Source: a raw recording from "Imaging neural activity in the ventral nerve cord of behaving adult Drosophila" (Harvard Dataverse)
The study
The authors open the thorax dorsally to image the nerve cord or neck connective by two-photon microscopy while a tethered adult fly moves its legs on an air-supported ball.

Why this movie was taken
It is one whole trial of many, collected to assess the functional properties of the DNa01 pair of descending neurons; there is no control group. Left: x-z cross-section of the neck connective, 0.166 µm/px horizontally; vertical is depth, scale unknown, and optics elongate spots. Cyan is GCaMP6s (calcium), red is tdTomato (activity-independent), white is both. Cyan rising relative to red reports calcium; shared shifts or changes suggest tissue motion. Spots are not individually identified and may include other axons; the fly's left and right are unrecorded. Frames are smoothed means of 2 scans, with fixed contrast per channel and no added motion correction. Right: simultaneous infrared side view, one snapshot per frame; computed yellow marks pixels that moved during that frame. Steps and walking direction are not resolved; the panel is black where video is missing (it covers 1.3-233.5 s). 350 frames, 0.669 s apart, 0-233.5 s. No air puff was detected.

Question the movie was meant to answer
Does the calcium signal in these axons change over the trial, do the axons change alike or differently, and how does any change relate to the fly's movements?

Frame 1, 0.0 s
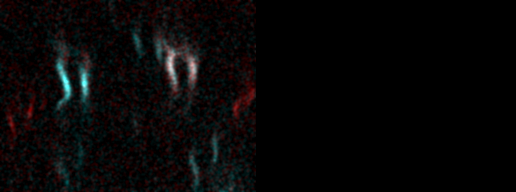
The DNa01 neurons are a pair of descending neurons whose cell bodies lie in the brain, one on each side. Each sends an axon through the neck connective to the ventral nerve cord, where leg motor circuits lie. Other work links DNa01 to walking and especially turning, so the two axons could fire together or unequally. Spikes admit calcium through voltage-gated channels, and GCaMP6s reports it with a decay of around a second or more, blurring individual spikes and steps. The trial tests how this descending signal varies as the tethered fly moves or rests.

Here the axons are cut in cross-section. The strongest profiles form two well-separated groups, plausibly the two sides of the connective: GCaMP6s dominates over tdTomato in one, while the two are nearly balanced in the other. That could mean higher calcium in the first, but unequal expression or resting fluorescence would look the same, so only later changes can decide. Fainter GCaMP6s profiles may be other axons. Most profiles appear doubled at similar spacing, so each doublet may be one axon caught twice as the tissue moved between the averaged scans. Behaviour is not yet recorded, so whether the fly is moving is unknown.

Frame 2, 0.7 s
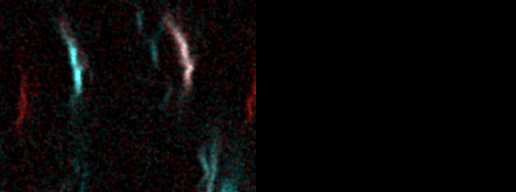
The connective held stiller between the two averaged scans this time, so each strong pair of profiles has collapsed into one elongated axon profile on each side. The tdTomato-only structures near the lateral edges and the faint deeper GCaMP6s pair also merge or nearly merge. Convergence in both fluorophores across the whole section supports the earlier suspicion that the doublets were single axons caught twice. The tissue was probably being displaced by neck muscle, gut or body movement, but with no video yet the source is a guess.

Neither axon shows a clear calcium change. One is still dominated by GCaMP6s, and the other still carries similar GCaMP6s and tdTomato. The first looks more continuous, but two overlapping scans would do that without any calcium entry. Because the difference between the two axons survives the movement, it belongs to the axons themselves, though unequal expression and unequal activity remain equally possible.

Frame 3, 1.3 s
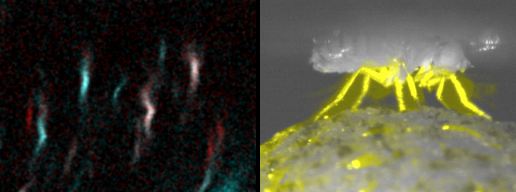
The fly is actively moving: its visible legs have swept through wide arcs and the ball surface has shifted beneath them. This fits walking, although steps and direction cannot be read. The connective is being displaced at the same time. Each strong axon profile has split into two, and the GCaMP6s-dominated pair and the balanced pair are separated by a similar large, oblique offset. Such a shared split supports one axon per side caught in two positions, rather than newly active neighbours. Leg and body movements probably pull on the neck tissue, but a single coincidence cannot exclude neck muscle or gut.

Neither axon shows a clear calcium change despite this movement. Each copy is dimmer than the single profile before, as expected when the two averaged scans no longer overlap, and each axon keeps its own balance of GCaMP6s and tdTomato. Without a resting period on video, both axons could already be active or both near baseline.

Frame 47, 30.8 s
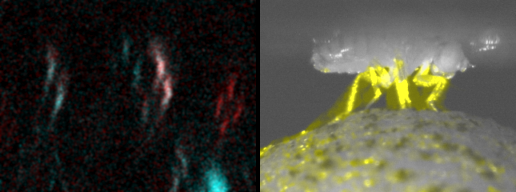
Calcium rises and falls in both axons on partly separate schedules, then drops in both around a brief stop, as a pause in descending drive would produce. In the balanced axon, GCaMP6s is well below tdTomato by 5-6 s, then more than doubles relative to it, slightly exceeding it at about 15-19 s. It dips again near 22-25 s and partly recovers by 27 s. The GCaMP6s-dominated axon keeps its excess but dips near 20-21 s and peaks near 25 s. Tissue motion alone should not shift this ratio, and the lateral structures stay tdTomato-only, so firing probably changed, although unequal expression may still contribute to the difference between the axons.

The fly walks until about 28 s. At 28.8-29.4 s the ball stops under it while only a leg at the head end, probably a foreleg, swings through the air. Ball movement is still weak at 30.1-30.8 s. Across the stop the dominant axon loses nearly half its ratio and reaches only a modest GCaMP6s excess, while the other falls by about a quarter. The connective keeps shifting, which probably brings the bright deep GCaMP6s patch into view.

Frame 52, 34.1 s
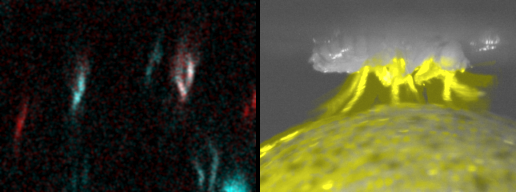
Calcium probably climbs again in the axon that fell around the recent stop, while its partner lags. The first axon reaches its lowest ratio, close to balance, at 31.4 s. Its GCaMP6s then gains on tdTomato over about two seconds and clearly dominates from 32.8 s through 34.1 s. That lasts across several frames although the profile keeps splitting and merging, so tissue motion alone explains it poorly. The other axon stays tdTomato-weighted and flat through 33.5 s. At 34.1 s its GCaMP6s rises by about a third, which may be the start of a recovery, though one frame cannot establish it. The pair has returned to unequal signals, as expected if the two neurons are driven separately, although differing expression could still exaggerate the gap.

The rise follows a change in behaviour: the drawn-in legs reach outward from 31.4 s and much more of the ball surface moves at 32.1 s. Ball movement drops at 32.8 s without a matching GCaMP6s fall, though the indicator's slow decay could bridge such a gap. Renewed walking with asymmetric descending drive is plausible, but turning cannot be read from this view.

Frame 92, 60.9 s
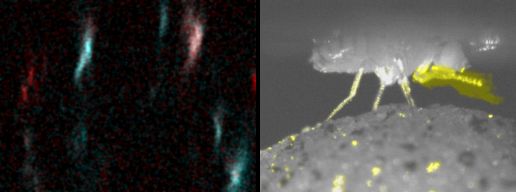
Calcium rises and falls more than once in each axon, with a brief shared loss around a short stop, consistent with drive that is partly tied to walking and partly separate. The usually tdTomato-weighted axon reaches balance at 36.1-36.8 s, falls to about half that ratio by 40-41 s, is back at balance from 44.2 to 47.5 s, declines to a low near 55.5 s, and rises again by 58-60 s. Repeated bursts of firing probably cause this, since tissue motion should not alter the ratio so steadily. Its partner falls from a clear GCaMP6s excess to near balance at 38.8-39.5 s, recovers by 42-43 s and peaks near 53 s, when the first axon is already declining.

The fall near 39 s accompanies a one-frame stop at 38.1 s, when legs and ball are still, although both axons had begun to fall before it. Otherwise the fly moves vigorously until about 60 s. By 60.9 s it is largely standing: the ball is nearly still and only one leg swings, lifted clear of it, perhaps grooming. Both ratios have already dropped, the dominant axon's by about a quarter, but it keeps a clear GCaMP6s excess, probably in part residual indicator signal. Both axons shift together, indicating a new tissue position.

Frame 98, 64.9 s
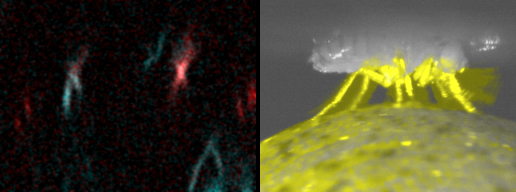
Calcium probably drains from both axons while the fly stands, which is what falling descending drive during a pause would produce. The tdTomato-weighted axon loses more GCaMP6s through 62.9-63.6 s, ending at less than half its ratio at 60.9 s, and its partner slips from GCaMP6s-dominated to near balance by 63.6 s. This gradual fall suggests that the partner's high signal at 60.9 s was partly residual indicator decay.

Until 63.6 s only a leg at one end keeps swinging while the ball stays still, so that leg's movement does not sustain either signal. By 64.2 s most visible legs move and the ball shifts strongly, fitting resumed walking. The partner then partly regains GCaMP6s by 64.9 s, tentatively, while the first axon stays low, so walking need not raise both at once.

The connective already shifts at 62.9 s, so ball movement is not required, but its profiles separate most at 64.2 s, as whole-body movement resumes.

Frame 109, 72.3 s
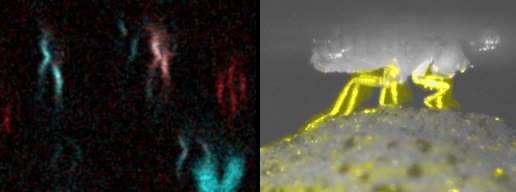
Calcium probably rises in both axons after walking resumes, as a shared increase in descending drive would produce. The axon that had drifted toward balance is already GCaMP6s-dominated by 65.6-66.2 s and stays so through 72.3 s. Its tdTomato-weighted partner lags: its GCaMP6s gains at 66.2 s, comes closer to tdTomato at 67.6-68.2 s, then holds a modest tdTomato tilt through 70.9 s. The ratio persists while the profiles split and merge, so tissue motion alone explains the rise poorly. The partner's low signal at 64.9 s therefore looks like a delay rather than failure to join the renewed walking.

Ball movement is strong at 64.9-68.9 s, weak at 69.6 s, and strong again at 70.2-70.9 s; both axons bridge this lull, perhaps through slow indicator decay. At 71.6-72.3 s the ball moves only weakly, the legs at one end are drawn in, and the partner tilts further toward tdTomato, a tentative decline. The deep GCaMP6s patch reappears with this posture, as at 30.8 s, so body posture probably displaces the connective.

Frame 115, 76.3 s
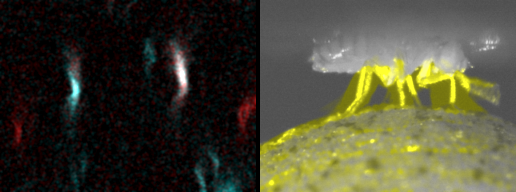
Calcium probably rises in the tdTomato-weighted axon while its partner's falls and then recovers, so the pair appears to receive separate descending drive as the fly moves vigorously again. Its legs swing out and the ball moves strongly at 72.9 s, while the first axon is still tdTomato-weighted, which supports the tentative decline at 72.3 s. Its GCaMP6s then gains steadily, by about half overall, and is near balance by 74.9-75.6 s. At 76.3 s it is still close to balance, though the overlapping scans brighten the profile enough to make the ratio harder to judge. The rise outlasts several tissue displacements, and the lateral tdTomato-only structures do not gain GCaMP6s, so motion explains it poorly.

The partner changes the opposite way: its ratio falls by nearly half between 72.3 and 74.9 s, leaving only a slight GCaMP6s excess, before largely recovering by 76.3 s. A displacement shared by both axons cannot easily produce these opposite changes. Ball movement weakens at 73.6 and 74.9 s without reversing the first axon's rise, as slow indicator kinetics would allow. The deep GCaMP6s patch recedes as the drawn-in legs extend, again linking connective position to posture.

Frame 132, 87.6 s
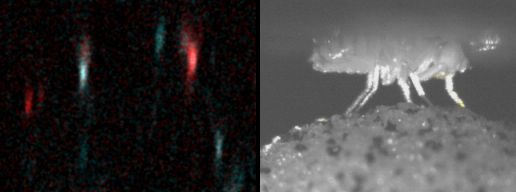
Calcium probably drains from both axons as the fly settles into its stillest posture so far, repeating the pause near 63 s, but the two fall at different times. The tdTomato-weighted axon is still near balance at 78.3-80.3 s, then loses GCaMP6s from 81.6 s, while legs and ball still move strongly, and is clearly tdTomato-dominated by 87.6 s. Its drive may therefore weaken before walking stops. The partner holds high GCaMP6s through 85.6 s, when the ball is already still and only a leg at one end swings, then pales toward balance by 87.6 s. Slow indicator decay could account for some of that lag.

The neighbouring faint GCaMP6s profile does not fade, arguing against a general loss of GCaMP6s signal. With nearly all movement gone, 87.6 s approximates a resting state; the ratios still differ, so unequal expression or baseline calcium probably contributes. The large profile splitting also ceases after walking subsides, supporting body movement as its main source.

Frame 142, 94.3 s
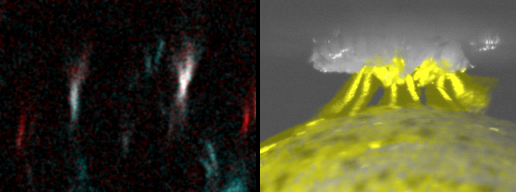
Calcium probably rises strongly in one axon and barely in the other as the fly leaves its longest clear rest and walks again, so descending drive seems to return with walking, but unequally. At 89.0 s legs and ball are still, one axon is strongly tdTomato-dominated and its partner is near balance. Vigorous leg and ball movement has begun by 89.7 s, with both axons still low. The tdTomato-dominated axon then gains GCaMP6s steadily, partway by 91.0 s and near balance from 92.3 s through 94.3 s, about four times its resting ratio. The partner only fluctuates between balance and a slight GCaMP6s excess from 92.3 s, far below its level during earlier walking. The delay I described for the first axon after earlier pauses is therefore not a fixed rule.

The calcium rise follows visible movement, but GCaMP6s's slow rise and the coarse sampling prevent deciding whether firing leads or follows walking. Profile splitting returns with movement, yet the lateral structures stay tdTomato-only and the neighbouring faint GCaMP6s profile does not brighten, so displacement alone explains the ratio rise poorly.

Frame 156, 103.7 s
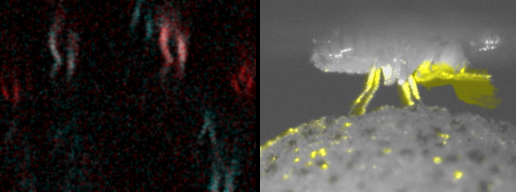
Calcium probably drains from both axons as walking wanes, and this time they fall nearly together, consistent with a shared loss of descending drive. Both still hold substantial GCaMP6s at 95.7 s, just before ball movement weakens at 96.3 s and becomes intermittent. The axon that had reached balance then tilts toward tdTomato by 97.7 s and is clearly tdTomato-dominated by 100.4 s, when legs and ball are still. Its partner loses its GCaMP6s excess and becomes tdTomato-weighted at 100.4-102.4 s. That ratio is below the near-balance I took as rest around 87.6-89.0 s, so residual calcium may have remained then.

The neighbouring GCaMP6s profile persists, arguing against general signal loss. Small leg movements at 102.4 s restore neither axon. Most legs and the ball move briefly at 103.0 s, but by 103.7 s legs at one end sweep off a nearly still ball, perhaps grooming, and the connective shifts and splits again; tissue displacement therefore needs no walking. Both axons edge up after that brief bout, the partner back to balance, but two frames of displaced profiles make recovery tentative, and the first axon remains tdTomato-dominated.

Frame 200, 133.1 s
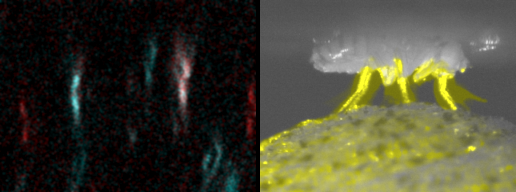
Calcium stays low in both axons while the fly stands, then returns in each at different times once it walks, as expected if the pair shares a loss of drive at rest but is driven separately in motion. From 104.4 to 107.0 s the ball is still, with at most one leg swinging, and both axons are tdTomato-weighted, so the recovery suggested at 103.7 s did not hold. Strong movement returns at 107.7 s. The usually tdTomato-weighted axon recovers first, by 108.4 s, while its partner stays low until about 110 s. Then the partner gains a GCaMP6s excess at 110-115 s as the first axon slips back.

The roles then reverse: the first axon climbs to near balance by 119 s and a slight excess at 122-128 s, while the partner sinks below balance near 120 s. The partner rises briefly alongside it at 125-127 s, falls to balance by 129 s, and is strongly GCaMP6s-dominated by 133.1 s as the first axon tilts back toward tdTomato.

These opposite changes cannot come from fixed expression differences or a shared displacement, and the lateral structures stay tdTomato-only. Apart from a momentary stop at 112.4 s, the fly keeps moving after 107.7 s, so overall movement does not set the balance. In other flies the left-right difference in DNa01 firing predicts turning (PMC12279373); turning is plausible but unreadable here.

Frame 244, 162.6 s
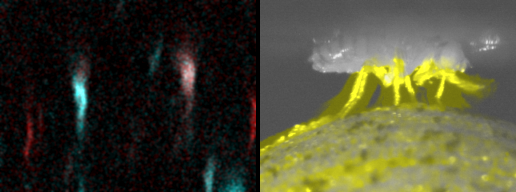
Calcium dips in both axons around a brief stop and recovers in both with renewed movement, before falling mainly in one, so shared and separate descending drive seem to alternate. The fly is almost motionless at 136.5-137.1 s, with ball movement already weaker at 135.8 s. The tdTomato-weighted axon falls to about half its earlier ratio by 137.1 s, and its partner drops from a strong GCaMP6s excess to balance by 139.2 s, continuing after movement returns at 137.8 s. Both recover by 141-142 s. The partner dips once more near 144.5 s, then is strongly GCaMP6s-dominated from 146.5 s.

The first axon reaches balance or a slight excess at 149-154 s, then loses about a third of its ratio by 155.2 s and fluctuates with a tdTomato tilt through 162.6 s. The partner weakens at the same time but keeps a clear GCaMP6s excess. Ball movement is weaker at 152.5 s, when the first axon peaks, and stronger at 155-162.6 s, so ball movement does not set this axon's calcium.

At 143.2 s, with legs widely splayed, both axons and the faint neighbour split by a similar large oblique offset, fitting whole-connective displacement. The lateral structures gain no GCaMP6s through these changes, so the ratio changes probably reflect firing.

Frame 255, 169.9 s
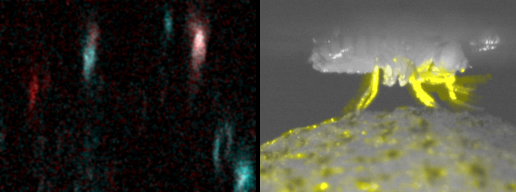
Calcium probably rises in the tdTomato-weighted axon while its partner's drains, so the pair again appears to receive partly separate descending drive. The first axon gains GCaMP6s from 163.2 s, reaches near balance by 164.6-165.3 s and holds it through 168.6 s. The partner begins to lose its strong GCaMP6s excess over the same period, is weaker by 165.9 s, and approaches balance by 167.9-169.9 s. A displacement shared by both axons cannot easily produce these opposite trends.

Ball movement falters at 163.9 s, returns at 164.6 s, stops for a single frame at 165.3 s and is strong again at 165.9 s. The first axon's rise begins while the fly is moving and simply persists through this momentary stop, as slow indicator decay would allow, so it gives no sign that this axon's drive precedes walking.

By 169.9 s the first axon tilts back toward tdTomato, with both axons displaced together, so its decline is tentative. Some legs are drawn in and the deep GCaMP6s patch is stronger, again fitting posture-linked displacement.

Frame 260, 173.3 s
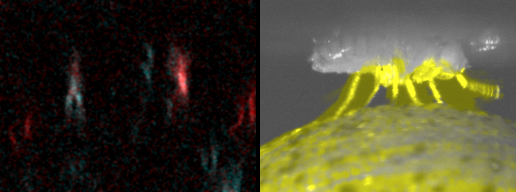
Calcium probably drains from both axons as the fly pauses, as a shared loss of descending drive would produce. The ball is nearly still from 170.6 s, and leg movement dwindles to one leg by 171.9-172.6 s. Over that time the tdTomato-weighted axon steadily loses GCaMP6s until tdTomato clearly dominates, confirming the tentative decline at 169.9 s, while its partner settles near balance. The neighbouring GCaMP6s profile persists, arguing against general signal loss.

At 173.3 s nearly all legs and the ball move vigorously, yet both axons remain low, as at 89.7 s. Visible movement again precedes any detectable calcium rise, though indicator lag could hide early firing.

The connective shifts at 172.6 s with the legs almost still, so displacement does not strictly follow leg posture, as I had suggested; the two recordings are aligned only to about one frame, so this could instead be the first moment of walking. A profile carrying both fluorophores appears beside the neighbour at 172.6 s, as it did at 106.4-107.0 and 137.1 s, late in earlier pauses. Because tdTomato does not report calcium, it was probably moved into view, perhaps by neck or gut muscle, rather than newly activated.

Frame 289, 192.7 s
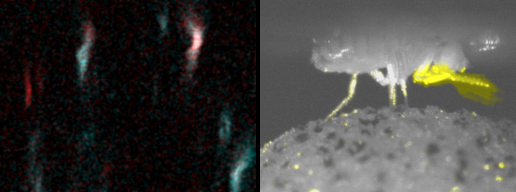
Calcium probably rises in both axons once walking resumes, as returning descending drive would produce, but they hold it differently. The axon that had settled near balance starts to rise at 173.9 s, is strongly GCaMP6s-dominated by 176.6 s and stays so through 190 s. Its tdTomato-weighted partner is still low at 176.6 s, comes close to balance at 180.0-180.6 s, then fluctuates with a tdTomato tilt through 189.3 s. Momentary stops, as at 174.6 and 188.0 s, drain neither axon. The order matches the recovery near 66 s but not those near 90 or 108 s. The faint neighbour shows no matching rise, so displacement explains these changes poorly.

The fly moves strongly until 192.0 s, and at 192.7 s it stands on a nearly still ball, swinging only a leg at one end, perhaps grooming. The dominant axon has already been falling since 190.7 s and by 192.7 s has lost about half its peak ratio, so its drive may weaken before walking stops. Its partner shows no such early fall and is still only modestly tdTomato-weighted, perhaps through residual indicator signal, because the stop has only just begun. The connective has shifted as a whole, bringing the deep GCaMP6s patches into view, so their brightening is probably not activity.

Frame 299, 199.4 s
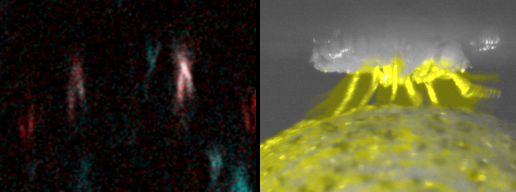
Calcium probably drains from both axons while the fly stands, then starts to return in one as walking resumes, as descending drive that falls and recovers with locomotion would produce. The axon that was near balance turns tdTomato-weighted by 194.0 s and strongly so by 196.0 s, when legs and ball are still. Its partner loses its GCaMP6s excess and tilts toward tdTomato by 194.7-197.4 s. This supports residual indicator signal at 192.7 s, and the leg swinging through 194.7 s sustains neither axon.

The legs begin moving by 197.4 s and drive the ball strongly by 198.0 s, with both axons still low. By 199.4 s the first axon has regained much of its GCaMP6s while its partner still tilts clearly toward tdTomato, the same order as near 90 s. Overlapping scans brighten that profile, but brightening alone should not shift its ratio.

A profile carrying both fluorophores appears beside the faint neighbour at 195.3 s, leaves at 196.0 s and returns at 197.4 s. The first appearance comes with the fly standing and the ball still, so walking is not needed to move it into view; neck or gut muscle is a more likely cause.

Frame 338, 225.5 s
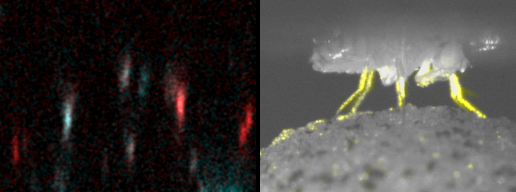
Calcium probably shifts from the usually tdTomato-weighted axon to its partner, so the pair again appears to receive separate descending drive, as near 133 s. The first axon reaches a slight GCaMP6s excess at 201.4-202.7 s, almost four times its ratio at rest, while its partner is still at its resting level through 203.4 s although the fly is walking. The partner then rises abruptly to a GCaMP6s excess by 205.4 s. Both hold substantial GCaMP6s at 208.1 s, during a brief slowing of the ball. The first axon drifts toward tdTomato from about 209 s, despite strong leg and ball movement, while its partner becomes strongly GCaMP6s-dominated by 218-221 s, a rise that spans a short stop at 219.4-220.1 s. Shared displacement cannot easily produce these opposite changes.

The fly stops again from 224.1 to 225.5 s. The first axon, low since about 221 s, is strongly tdTomato-dominated by 225.5 s. Its partner had begun to pale by 222.8-223.4 s, while the fly was still moving, and stays modestly GCaMP6s-weighted, probably in part through residual indicator signal.

The profile carrying both fluorophores reappears beside the faint neighbour during strong movement at 204.7 and 216.1 s, and at 225.5 s at rest with another deeper. It therefore marks a displaced connective rather than newly active axons or a particular behaviour.

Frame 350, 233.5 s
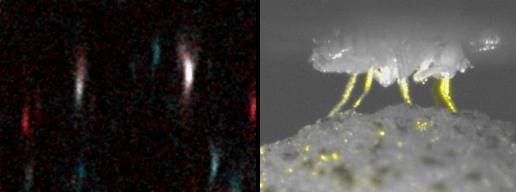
Calcium probably rises briefly and partially in both axons during a short bout of walking, drains as the fly stops, then returns in one with a second, very short bout. Legs and ball move vigorously at 226.1-228.8 s; the partner becomes strongly GCaMP6s-dominated, while the strongly tdTomato-dominated axon gains only some GCaMP6s, peaking around 228.8-229.5 s. From 229.5 s the ball is nearly still, and a swinging, lifted leg sustains neither signal: by 231.5-232.2 s the first axon is clearly tdTomato-dominated again and its partner is near balance.

Several legs move at 232.2 s, and legs and ball move strongly at 232.8 s before stopping again at 233.5 s. Over these two frames the first axon's ratio more than doubles to near balance, while its partner stays there. Overlapping scans and display clipping may exaggerate its brightness, but the lateral structures stay tdTomato-only, so new firing is likely.

Over the trial, after more than about a second of standing, each axon's ratio is typically less than half its walking value, and it returns around walking. Yet during sustained movement the two axons are nearly uncorrelated, consistent with partly separate descending drive. Whether that reflects turning remains unresolved.

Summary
DNa01 descending neurons carry commands from the brain through the neck connective to leg circuits in the nerve cord. Firing admits calcium, which GCaMP6s reports with a slow decay. The two main axon profiles, probably one per side, usually differ: axon A is GCaMP6s-weighted and axon B tdTomato-weighted.

Calcium drained from both axons, or stayed low, during every pause longer than about two seconds (61-64, 86-89, 100-102, 104-107, 171-173, 193-197 and 229-232 s) and usually fell around shorter stops near 29, 38 and 137 s. After more than about a second of standing, each axon's GCaMP6s-to-tdTomato ratio was less than half its typical value in movement. It returned around renewed walking, but not always in both axons. Calcium followed ball movement by about 1-2 s, although indicator lag could hide earlier firing.

During sustained movement the axons were nearly uncorrelated. B rose as A fell at 72-75 s. B was at or above balance at 122-128 s, then A dominated at 133 s. At 163-168 s B rose as A paled, and at 202-221 s the signal shifted from B to A. The connective moved repeatedly, splitting and displacing the profiles in both fluorophores, also in some frames with the fly standing.

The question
The movie answers much of it. Calcium very probably changes in both axons: the GCaMP6s-to-tdTomato ratio shifts across several frames, does not follow how widely the profiles split, and is absent from the lateral tdTomato-only structures. The axons change alike between walking and rest, and differently within walking. Whether the fly walks matters, but how much the ball moves does not set the signal: B peaks at 152.5 s as ball movement weakens. In another fly of this dataset, both main profiles also fall to about half during rest, but they stay more correlated with each other, so the independence seen here may depend on the fly or its behaviour. In other work, the left-right difference in DNa01 firing predicts rotation, forward speed is a weak correlate, and DNa01 hyperpolarizes at a brief stop (PMC12279373), a pattern that fits these data. Turning, step timing and whether firing leads walking remain unresolved here. Unequal expression may explain part of the A-B difference, and axon identity is unconfirmed.

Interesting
1. Neither axon consistently recovers first. A led after the pauses ending at 64, 173 and 226 s; B led after those ending at 90, 108, 138, 198 and 233 s. Near 202 s B was at its walking maximum while A was still at rest level. Recruitment order might reflect the direction of the first turn. I am fairly sure the order varies and unsure why. Faster calcium imaging with ball tracking, aligned to walking onset, would test it.

2. A lifted, swinging leg, probably a foreleg and perhaps grooming, sustains neither axon's calcium while the ball is still (29, 61-64, 193-195, 229-232 s). The neurons may be engaged by locomotion rather than by any leg movement. I am moderately sure of the pattern, since residual signal blurs its start. Comparing scored grooming, walking and rest bouts of matched length would test it.

3. Calcium sometimes falls while the fly is still moving but about to stop: B from 81.6 s and A from 190.7 and 222.8 s. Withdrawn drive might help end walking. I have low confidence, because similar falls occur with no stop soon after, as in B at 155 s, and could be changes in turning. Aligning many stops to calcium, then optogenetically silencing one DNa01 during walking, would test it.

